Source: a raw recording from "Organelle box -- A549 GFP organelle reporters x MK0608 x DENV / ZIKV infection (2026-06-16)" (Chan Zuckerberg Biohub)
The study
Live A549 human lung adenocarcinoma cells, each well carrying one GFP organelle marker and one mCherry virus reporter, are filmed with or without dengue or Zika virus, and with MK-0608 (an inhibitor of viral genome replication) or DMSO vehicle.

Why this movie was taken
It is one of 16 fields of well C4 (Zika virus, DMSO); companion wells with this marker are uninfected with DMSO, uninfected with MK-0608 (30 µM), and Zika with MK-0608. Top left: GFP-SEC61B (endoplasmic reticulum), maximum projection that may not span the whole cell depth. Top right: label-free phase, one plane. Bottom left: mCherry pAL17, a Zika translocation sensor; from general knowledge, such sensors are anchored in the endoplasmic reticulum and move to the nucleus when cut by viral protease. Bottom right: merge, GFP green, mCherry magenta. Spinning-disk confocal, 0.353 µm per pixel. Four frames, at 0, 6, 12 and 18 h after the first; filming began a few hours after virus addition, exact delay and dose not given. Cells can move, divide or detach unseen between frames. Gamma 0.7, fixed contrast; the brightest parts can saturate. No bleaching, drift or focus correction.

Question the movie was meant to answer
In Zika-exposed cells without antiviral, do the distributions of the endoplasmic reticulum marker and the virus sensor, and the cells' appearance, change over 18 h, and if so when and in which cells?

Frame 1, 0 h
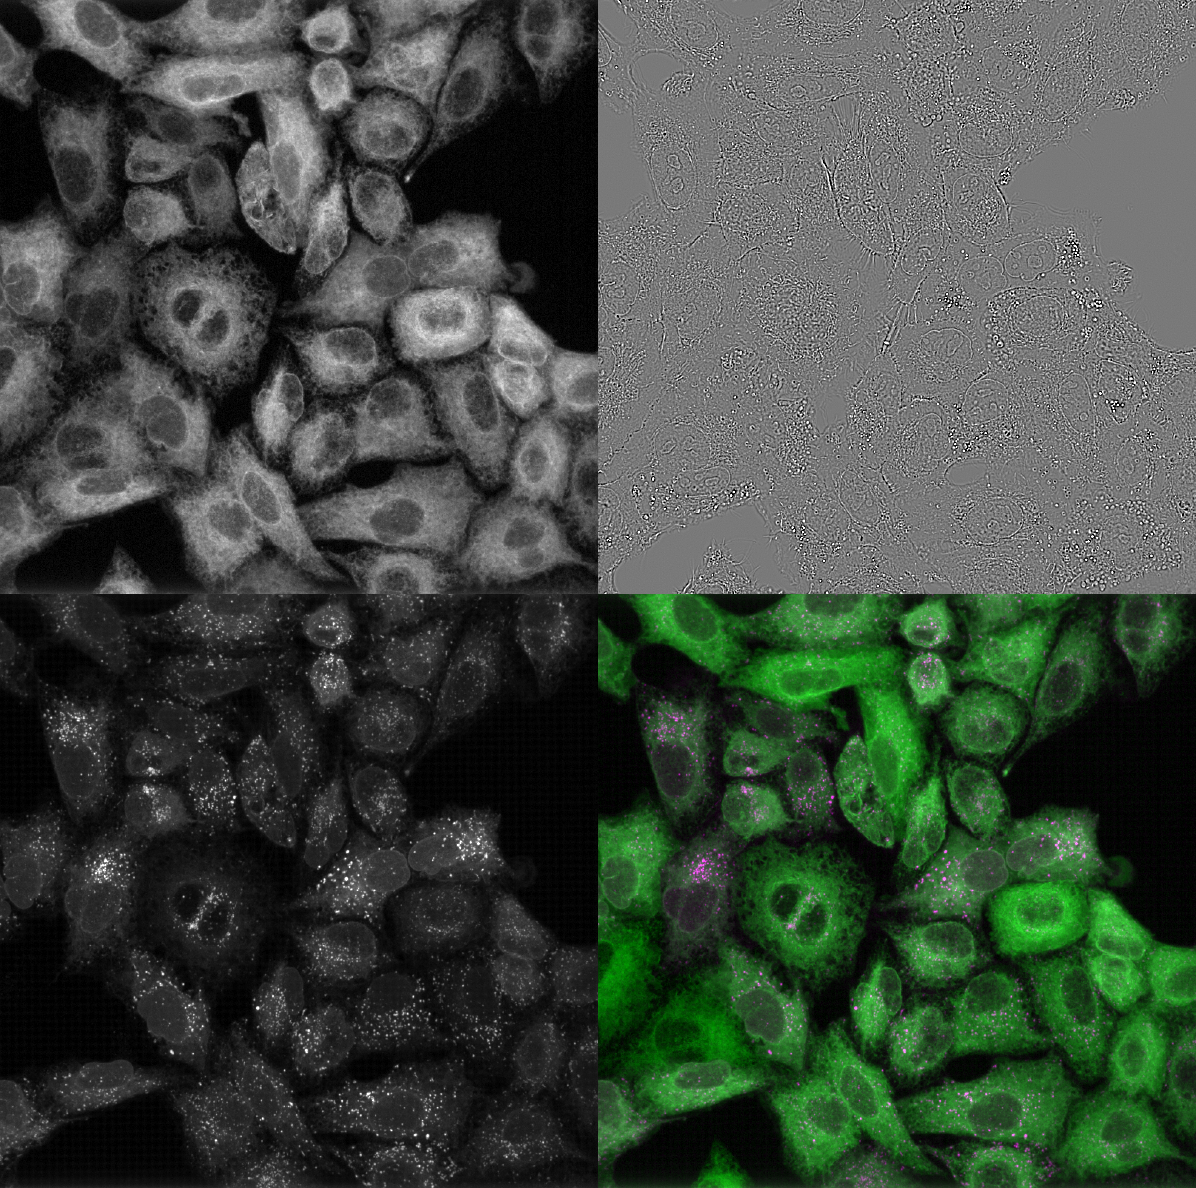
These A549 cells carry two reporters on the endoplasmic reticulum (ER), the membrane Zika takes over. SEC61B is part of the channel that feeds new proteins into the ER, so its GFP tag traces the sheets, tubules and nuclear envelope. In other work, Zika RNA is translated there into one polyprotein, cut partly by the viral NS2B-NS3 protease, and the membrane is remodelled into replication compartments. The sensor should stay anchored until that protease frees its mCherry portion to enter the nucleus, as in a published ER-anchored design (PMC9640912), so nuclear mCherry would report viral protein production, not merely entry. With no MK-0608, replication is free to proceed.

At this point the cells show no clear sign of advanced infection, and they resemble uninfected cells carrying the same reporters. Most are flat and spread, with ER extending from a sharp nuclear rim into a lacy periphery, best resolved in the large binucleate cell. Almost no nucleus outshines its cytoplasm in mCherry; the sensor gives faint cytoplasmic and nuclear-rim signal plus puncta, often clustered beside the nucleus. Those puncta are probably sensor in lysosomes or aggregates, since mCherry resists acid (PMC3931630); uninfected cells hold them too, so they do not mean infection. Sensor level varies widely: some SEC61B-bright cells carry only about a third of the usual amount, and a dimmer, flat cell near the lower edge has none detectable, so such cells could be infected while reporting it weakly or not at all. One slender cell already has gaps in its ER, perhaps vacuoles from stress.

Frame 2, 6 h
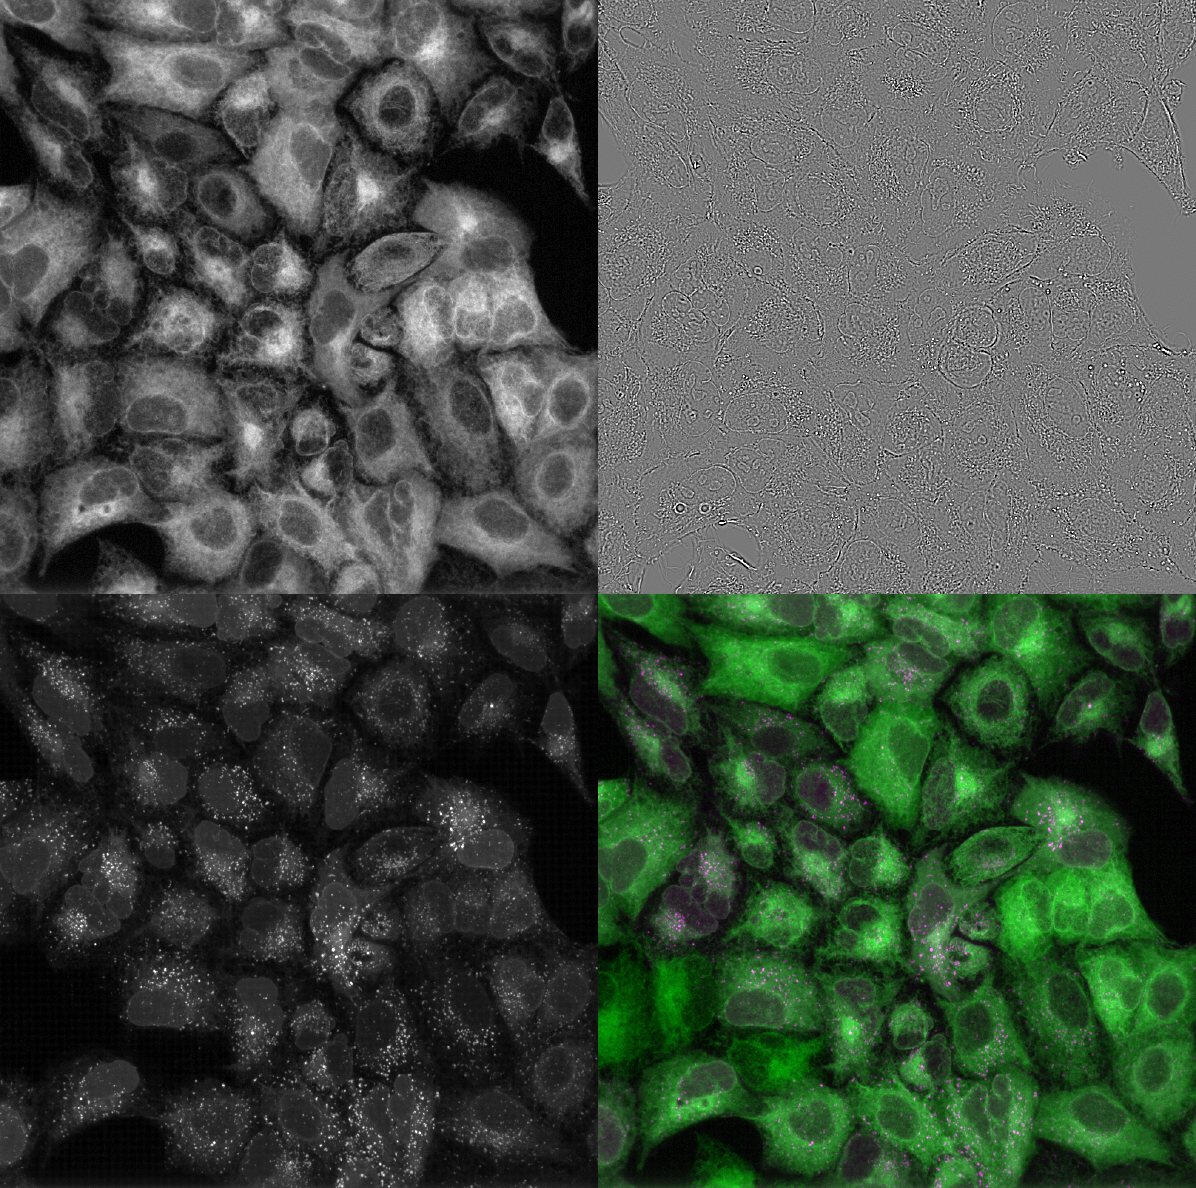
Many cells have now gathered their ER beside the nucleus, fitting the membrane remodelling by which Zika builds replication compartments; in other work, Zika draws ER clusters together into large perinuclear compartments rich in viral RNA (PMC10754076). SEC61B, mostly evenly graded at 0 h, forms a dense patch on one side of the nucleus in many cells, especially the smaller central ones, leaving a thin, lacy periphery. Strongly concentrated patches rise from under 0.1% to about 1.5% of the cell area. Uninfected cells can hold somewhat brighter ER beside the nucleus, but show no comparable rise. Several of these nuclei are indented toward the patch, as if the packed membrane presses on them, although lobed nuclei also occur in uninfected cells.

The sensor has not clearly followed. In nearly all cells nuclear mCherry stays at or below the level of the surrounding ER-rich cytoplasm, as at 0 h, and its slight rise is no larger than in uninfected cells. A few small cells near the edges of the field have smoothly filled nuclei, which may be the first cleavage, but protease activity in the others is either low or too recent to show. Uncleaved reporter still lies in the ER and puncta. Other cells keep evenly spread ER, so remodelling looks asynchronous.

The large binucleate cell can no longer be identified, and cells have filled some gaps. Two touching round cells with patchy ER could be stressed, dying or recently divided. One cell near the lower edge has round, SEC61B-free vacuoles.

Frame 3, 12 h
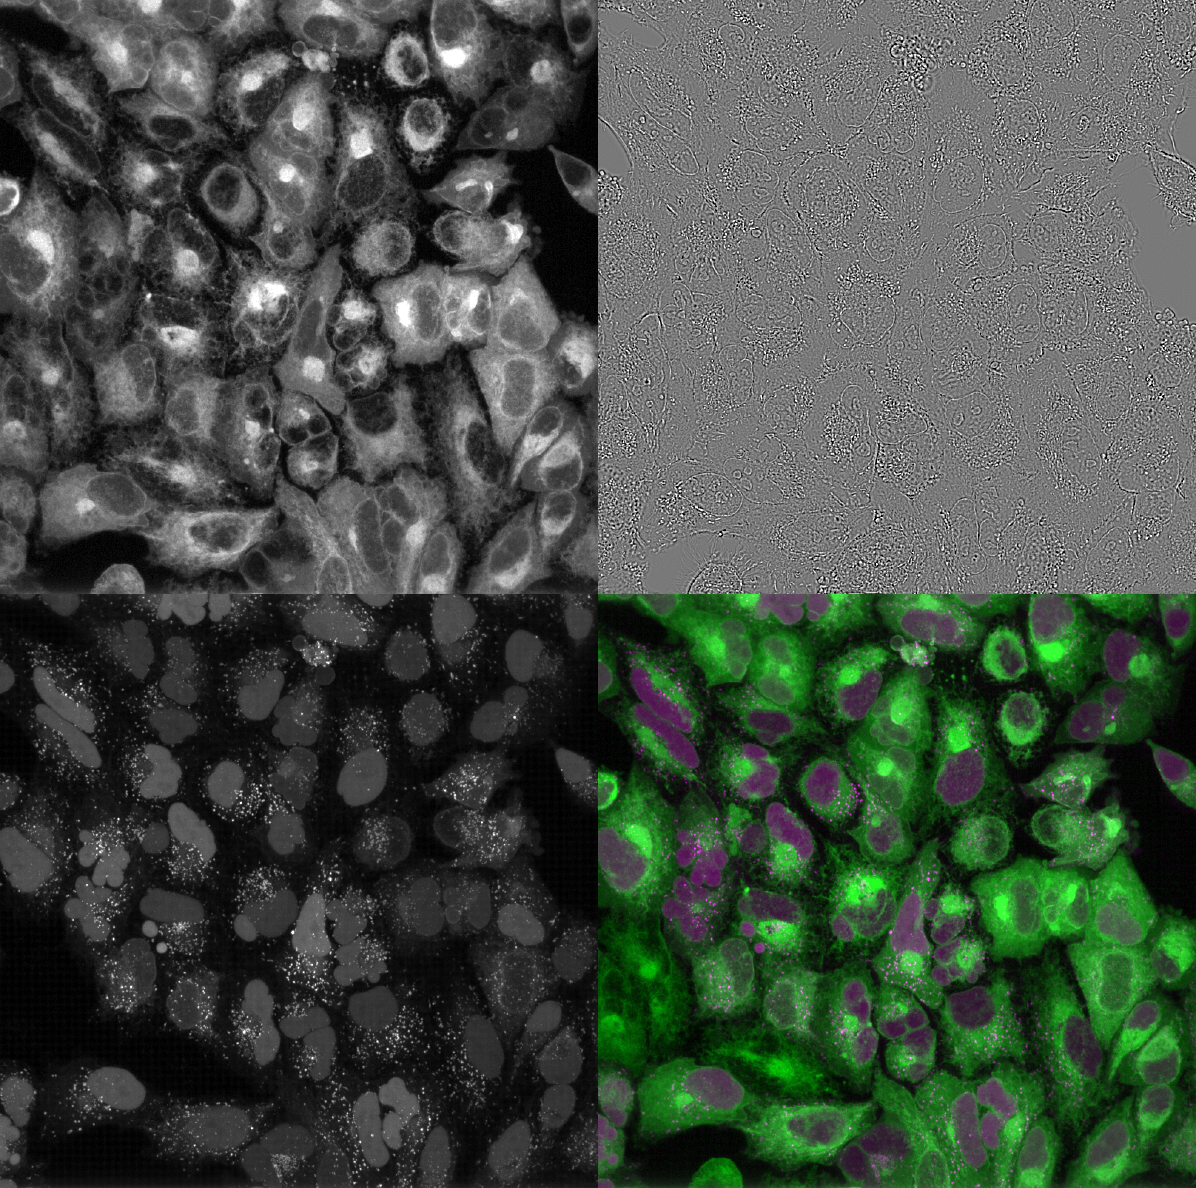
Infection has probably become productive in most of these cells, because the sensor now reports widespread viral protease activity. A smooth mCherry fill makes most nuclei clearly outshine their cytoplasm: the typical nucleus-to-cytoplasm ratio jumps from about 0.9 to 2, having not moved from 0 to 6 h. At the same time the faint ER-like sensor haze thins in many cells, as expected if anchored reporter is being cut and moved into the nucleus. Uninfected cells show neither change. Puncta persist, as expected if they are a lysosomal or aggregated pool.

Over the same interval, the loose ER patches have condensed into compact, often sharp-edged SEC61B bodies beside many nuclei, and dense ER has more than doubled in area. Such masses fit the dense ER tubule networks and convoluted membranes known from Zika infection (PMC7708840). Excess SEC61B can also stack ER, but uninfected cells with the same marker form almost no such bodies, so marker excess alone is an unlikely cause. The two readouts are not perfectly matched: some nuclei fill without a compact body, while a SEC61B-bright group with dense bodies shows weaker nuclear mCherry. That group had about the usual sensor level at 6 h, so its cleavage is probably late or slow.

Many nuclei are lobed around these masses, and a few cells have small mCherry-filled spheres resembling micronuclei. Near the upper edge, a blebbed, granular cluster suggests one cell has died. The two touching round cells may have survived as the neighbouring pair with lobed nuclei.

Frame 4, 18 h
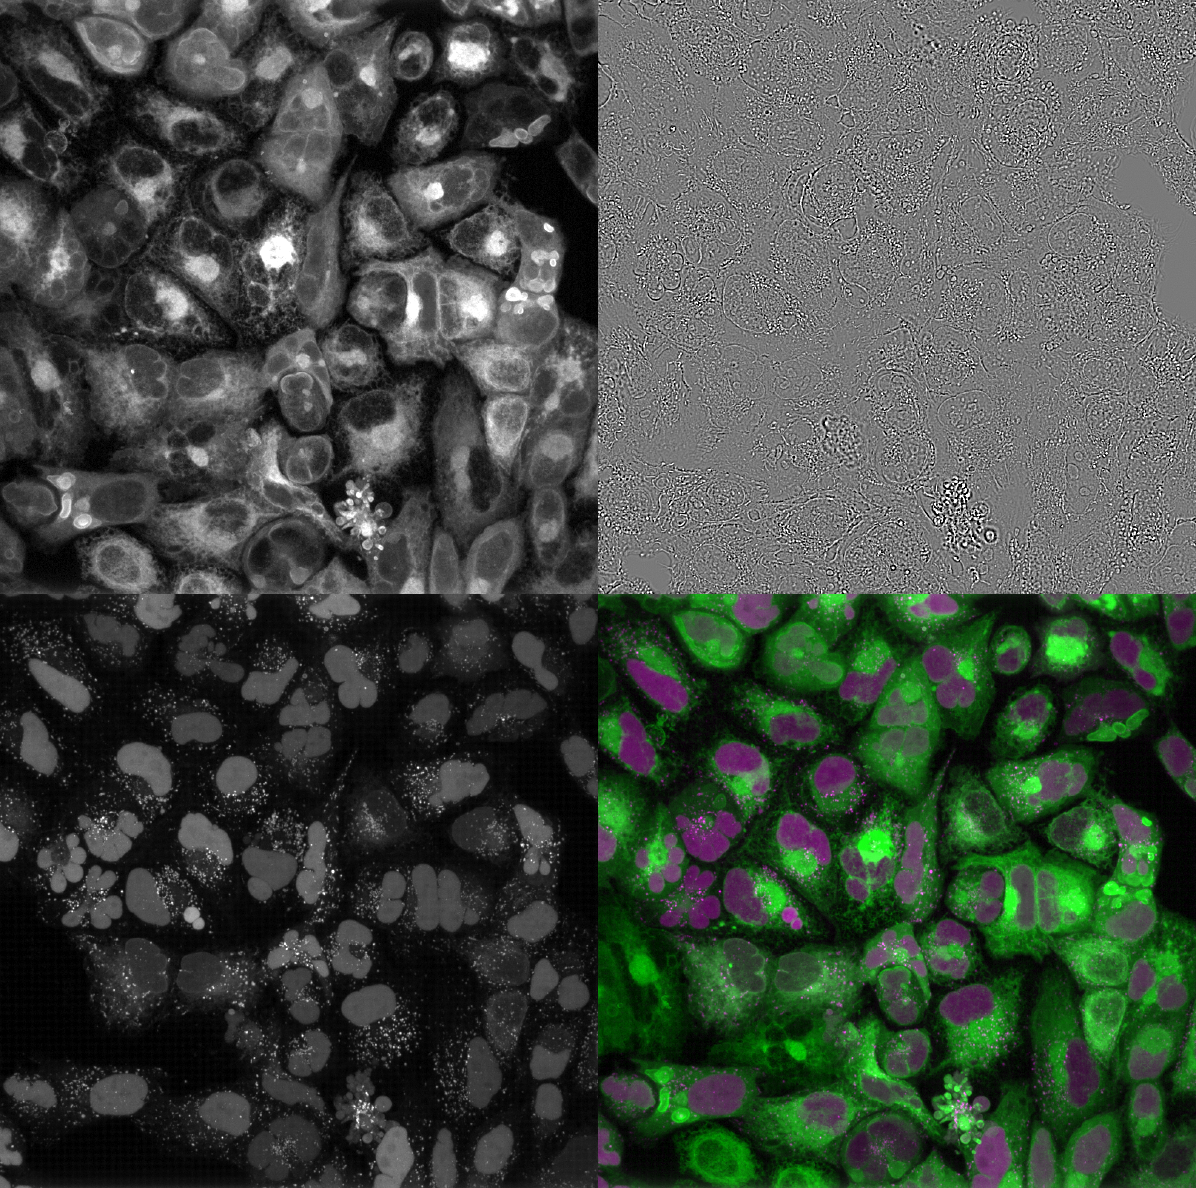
Most of the cells are now sustaining infection rather than newly reporting it. Nuclei that clearly outshine their cytoplasm have gone only from about three quarters to four fifths of those measured, as if most responsive cells had already crossed the protease threshold. Within them the shift continues: nuclei brighten further while the cytoplasm empties, so the typical nucleus-to-cytoplasm ratio climbs from about 2 to 3.5. The SEC61B-bright group with weaker nuclei, probably the same cells, now shows clearer nuclear mCherry, so they were likely late or slow to report. Several cells still have dim nuclei with sensor left in the cytoplasm, and these may be uninfected or late. Others cannot answer: a cell near the lower edge with evenly spread ER carries no detectable sensor anywhere.

Compact ER bodies persist over about the same area, and a few cells have added hollow rings and rods with bright SEC61B rims. These resemble stacked or whorled ER. Excess SEC61B may help such stacks form, but uninfected cells with the same marker lack them, so infection seems to be needed. Nuclei remain deeply lobed, some in petal-like clusters, perhaps moulded by ER masses or formed by faulty division; since uninfected A549 cells also have lobed nuclei, infection probably exaggerates the shape rather than creating it.

One cell near the lower edge has broken into blebs carrying both reporters, consistent with apoptosis. A second granular cluster nearby, clear in phase but faint in both reporters, may be another dying cell or its debris. Most neighbours stay attached, so overt killing remains limited despite widespread remodelling.

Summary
Zika uses the ER both to make its polyprotein and to build replication compartments, so ER shape and viral protease activity should change together. At 0 h, most cells had evenly spread SEC61B, and the sensor lay in faint cytoplasm and puncta, without nuclear enrichment. By 6 h, many cells had gathered ER into a patch beside an often indented nucleus, while nuclear mCherry had barely moved. By 12 h, sensor-filled nuclei were widespread and the cytoplasmic sensor was thinning, probably because protease had freed mCherry to enter the nucleus, and many patches had become compact ER bodies. By 18 h, slower cells had caught up, including a SEC61B-bright group, nuclear enrichment had deepened, and some cells held rings and rods of ER. A blebbed cluster at 12 h, and a fragmenting cell and perhaps a second cluster at 18 h, suggest some death, but most cells stayed attached. Infection therefore appears to remodel cells well before it destroys them, although cells were not tracked continuously.

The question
Yes, all three change. ER gathers beside the nucleus in many cells by 6 h and is compact by 12 h. The sensor shows no clear population shift at 6 h (nucleus-to-cytoplasm ratio about 0.9, as at 0 h), then shifts strongly in most cells by 12 h (about 2) and further by 18 h (about 3.5). Cell appearance changes through more deeply lobed nuclei and occasional death. A minority keep dim nuclei; some hold uncut sensor, while others, including a cell with evenly spread ER near the lower edge, carry no detectable sensor and cannot report.

The movie answers clearly that and roughly when these changes occur, with 0, 6 and 12 h as the key frames. It answers "in which cells" only partly, because six-hour gaps break most identities and sensor level varies. Companion fields support a viral cause: two uninfected fields, one with DMSO and one with MK-0608, show neither sensor-filled nuclei nor a rise in compact ER bodies over 18 h, and a second field of this well repeats both. In one Zika field with MK-0608 the changes come late and weakly: some nuclei fill by 12 h, more by 18 h, and dense ER reaches only at 18 h the area seen here at 6 h. The drug there delays the changes rather than abolishing them, which points to genome replication as the driver of their timing.

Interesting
1. ER gathers before the sensor signal appears. Remodelling may begin at low protease levels, or nuclear mCherry may simply accumulate slowly; gathered ER also concentrates uncut sensor beside the nucleus and could hide weak release. The order is fairly secure for the population, but not for single cells. Imaging every 15–30 minutes with tracking, plus NS3 and double-stranded RNA staining, would test it.

2. Some ER becomes sharp-edged blocks, then hollow rings and rods are seen. These may be convoluted membranes, or ER stacked by tagged SEC61B in infected cells; SEC61B excess alone is unlikely, since uninfected cells with the same marker lack them. The shapes are clear, their identity is not. Correlative electron microscopy, and infected cells with SEC61B tagged at its native level, could separate these.

3. Nuclei become petal-like, and some cells contain mCherry-filled spheres resembling micronuclei. ER masses could mould nuclei, or division could fail; both are plausible. Lobed nuclei also occur in uninfected cells, so the shape alone is not a sign of infection. If the spheres are micronuclei, their filling suggests they can import or retain the sensor. DNA and lamin labels, filmed through mitosis with and without a division block, would distinguish these.

